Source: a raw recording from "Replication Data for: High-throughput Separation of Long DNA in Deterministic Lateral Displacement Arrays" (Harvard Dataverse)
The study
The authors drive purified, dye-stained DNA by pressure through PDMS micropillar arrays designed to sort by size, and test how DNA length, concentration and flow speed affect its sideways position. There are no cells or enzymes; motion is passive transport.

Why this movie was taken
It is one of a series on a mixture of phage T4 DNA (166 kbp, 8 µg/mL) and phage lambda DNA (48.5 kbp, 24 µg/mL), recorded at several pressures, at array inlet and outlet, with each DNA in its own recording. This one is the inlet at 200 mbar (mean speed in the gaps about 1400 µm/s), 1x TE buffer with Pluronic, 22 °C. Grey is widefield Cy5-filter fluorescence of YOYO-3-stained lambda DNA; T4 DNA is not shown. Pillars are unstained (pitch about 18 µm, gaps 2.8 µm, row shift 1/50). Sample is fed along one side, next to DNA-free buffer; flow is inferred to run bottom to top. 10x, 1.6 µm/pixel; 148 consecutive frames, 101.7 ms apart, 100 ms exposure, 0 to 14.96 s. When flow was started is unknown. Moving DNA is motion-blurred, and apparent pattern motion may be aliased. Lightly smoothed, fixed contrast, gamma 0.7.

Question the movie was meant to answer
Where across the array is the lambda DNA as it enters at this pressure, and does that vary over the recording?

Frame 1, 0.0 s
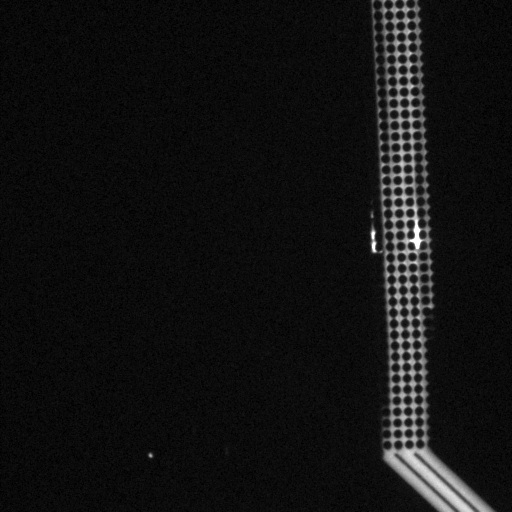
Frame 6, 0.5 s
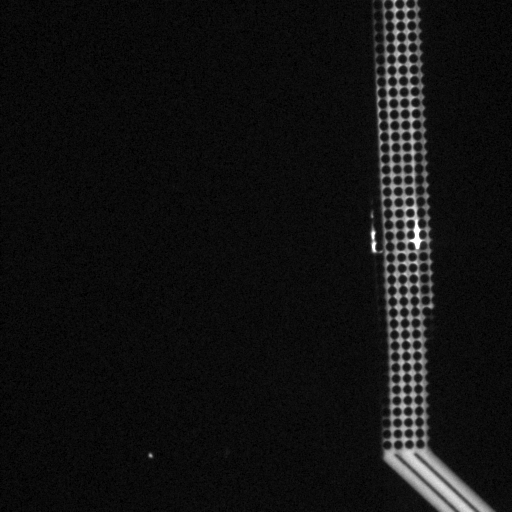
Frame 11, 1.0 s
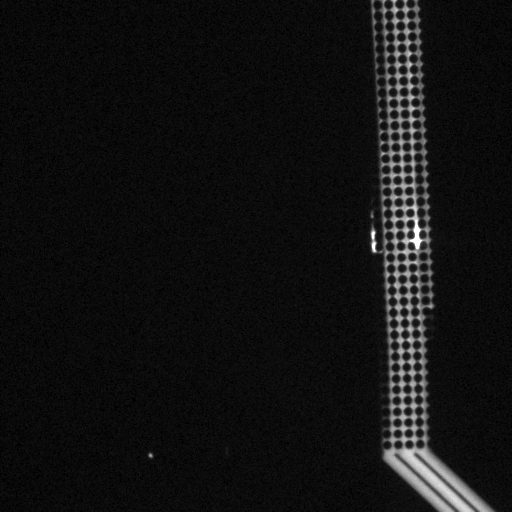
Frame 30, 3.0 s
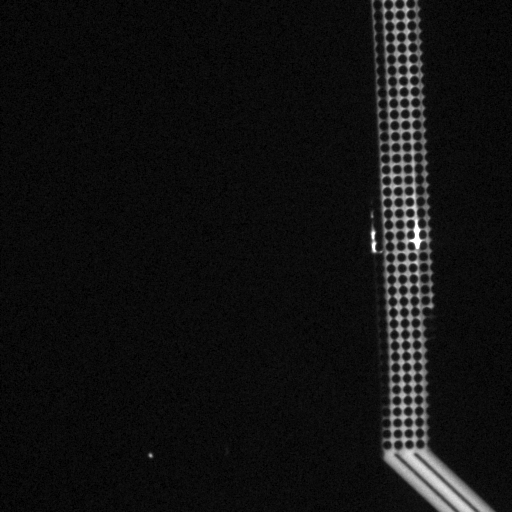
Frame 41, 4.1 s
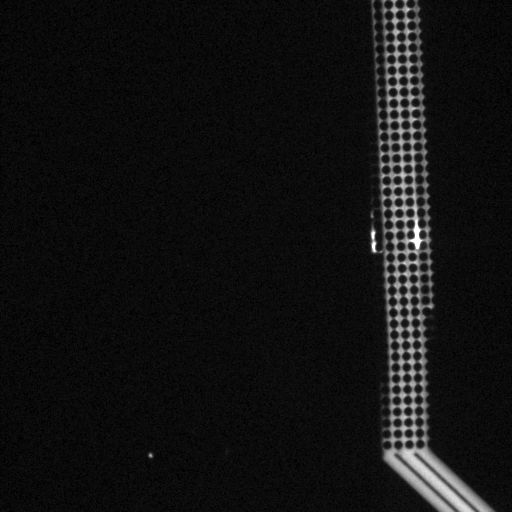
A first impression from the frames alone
Irregular DNA pulses arise inside the array although the feed is steady. Seen: the feed glow is constant to about 1%, yet the fringe lane receives about sixteen pulses, 0.4 to 1.5 s apart, and relative fluctuation grows along the array. Known: at DNA levels above coil overlap, elastic flow fluctuations make concentration waves in pillar arrays; lambda here is well below its quoted overlap. Inference: the cause may be slight wavering of the sample-buffer boundary, or elastic effects appearing in a dilute mixture that also holds longer, unseen T4 DNA, which overlaps at lower concentration and relaxes more slowly.

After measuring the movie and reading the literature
DNA pulses start where sample meets buffer
Irregular puffs of DNA do run up the lane next to the clean buffer, but in the slower recordings the brightness change shows first where the DNA and buffer streams meet, at the edge of the pillar array, so they probably come from an unsteady stream edge rather than from inside the array.

Missing evidence first. No DNA-free dye, bead, single-DNA or pressure record was available, so the driver of these pulses is untested. An event-by-event test was inconclusive: mouth brightening preceded 17 of 23, 14 of 19 or 13 of 15 pulses depending on threshold, against 59% by chance.

Lambda DNA enters the array as a bright stream beside clean buffer. The first reader saw irregular pulses in the faint lane on the buffer side and took them to arise inside the array. The pulses are real: they travel up the lane in consecutive raw frames, form slanted kymograph streaks and move at roughly 680 um/s. Averaging or excerpting did not make them, since the frames are raw and unrepeated; but the 100 ms exposure blurs them, and at 1000 and 3000 mbar the flow outruns the camera, so timing there is aliased. Fixed contrast and gamma do not create travelling packets, and intensities were linearised. The count is 11 to 21 depending on threshold, with no sharp period. The lambda feed is steady to 0.35% detrended.

Two parts of the claim fail or shrink. The change is already present at the mouth, below the first pillars: it predicts the first-row fringe one frame later better than in the same frame in 3 of 5 movies; in the two fastest the order is unresolved. Mouth and fringe are linked above a time-shift null in 5 of 5, weakly for T4 at 200 mbar, and the main-movie link drops below its null once the same-frame first-row signal is removed. I read this as an unsteady stream edge, magnified because the lane carries only about 3% of a core lane's signal. Sideways movement is inferred; brightness is what was measured. Second, growth along this lane is a falling mean: absolute fluctuation declines.

Core lanes do fluctuate more with distance, lane 1 from 1.6% to 13%. I first tied this to stuck DNA deposits, but the matching loss of upstream pattern holds in only 4 of 20 lane-movie combinations and never at 1000 or 3000 mbar, so distance is an equal explanation.

Elastic stress is plausible: the paper lists C/C* 0.62 for lambda and 0.53 for T4, computed separately, so lambda is not 'well below' overlap. Correlation times shorten with speed, but advection also does that, and pressure imbalance would move the same edge.

The nearest paper is the source itself: it reports instabilities in this mixture's stream, citing a 3 bar video, and inlet pulsing of concentrated T4. A later paper of the group attributes inlet waves to the channel-to-array transition. What remains is a modest low-pressure case of a known kind.

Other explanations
A. Elastic flow instability as driver (about 40%, inference). For: authors give C/C* 0.62 (lambda) and 0.53 (T4), calculated separately, so the mixture may be near overlap; correlation time shortens with speed (1/e lag 4, 2, 1 frames at 100, 200, 1000 mbar). Against: advection of any pattern shortens times too; 1000 mbar is undersampled; no dilute or DNA-free control.
B. Inlet pressure imbalance or controller noise (about 35%). For: would move exactly this boundary; slow drifts occur (fringe mean doubles by the end of the main movie and halves in T4 200 mbar). Against: no fixed period; core lanes are not moved together (neighbour r -0.14 to -0.07 below the deposit in the main movie), though a uniform core would hide a shift. Not excluded without pressure logs.
C. Unsteady DNA or wake at the channel-divider tip (about 15%). For: variance hot spot at (398,450); nearby pixel r=-0.48, picked as the minimum. Against: hot spot fails its null, -0.23 vs 0.39.
D. Chance arrival of few molecules: cannot be excluded as a contributor, above all for T4 with its uneven feed; for lambda, packets lasting several frames and kept over 130 px argue against it as main cause.
E. Optical bleed from the array into the mouth window: can add same-frame correlation, but does not give a one-frame lead.
F. Lamp flicker or bleaching: excluded by the steady feed.
G. Pulses generated inside the array (first reader): disfavoured at 100 and 200 mbar, unresolved at 1000 and 3000 mbar.

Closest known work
Nearest: PMC9611613 (opened), same sample and device; reports sample-stream instability for this mixture (3 bar video) and inlet pulsing of concentrated T4. Left as new: only that weaker pulses exist at 100-200 mbar and show first at the mouth.
PMC10603618 (opened, passages): concentrated lambda DNA in triangular pillar arrays; inlet waves at high flow rate attributed to the channel-to-array transition. Same place; concentration above overlap, other pillars.
PMC10893274 (opened, passages): DNA waves at C/C* about 4; mentions stripes likely from sample concentration fluctuations and focusing in inlet channels.
PMC6412290 (opened, passages): polymer stream between side streams fluctuates at the liquid interfaces, more at high flow. No pillars or DNA.
PMC8602347 (not opened, abstract only): unstable pressure or flow is a well-known microfluidics problem.

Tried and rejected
Feed as source: r 0.14, below null 0.26. Fringe growth as amplification: absolute SD falls. Divider-tip hot spot as pacemaker: fails its null. Exchange between fringe and lane 0: wrong sign, +0.30. Fixed spectral line: none. Deposits as the general source of core fluctuations: only 4 of 20 lane-movie combinations; my earlier single-lane example (lane 1, 200 mbar) is borderline, 0.22 and 0.17 vs null 0.21. Core lanes fluctuating independently past the deposit: not true for lanes 0 and 1, r 0.32-0.42 in three of five movies. T4 200 mbar as a clean replicate: feed unsteady, pulses nearly stop from about 11 s and return in the last frames. Event-by-event mouth test: inconclusive. Core-lane speeds below the deposit: too weakly correlated to use.

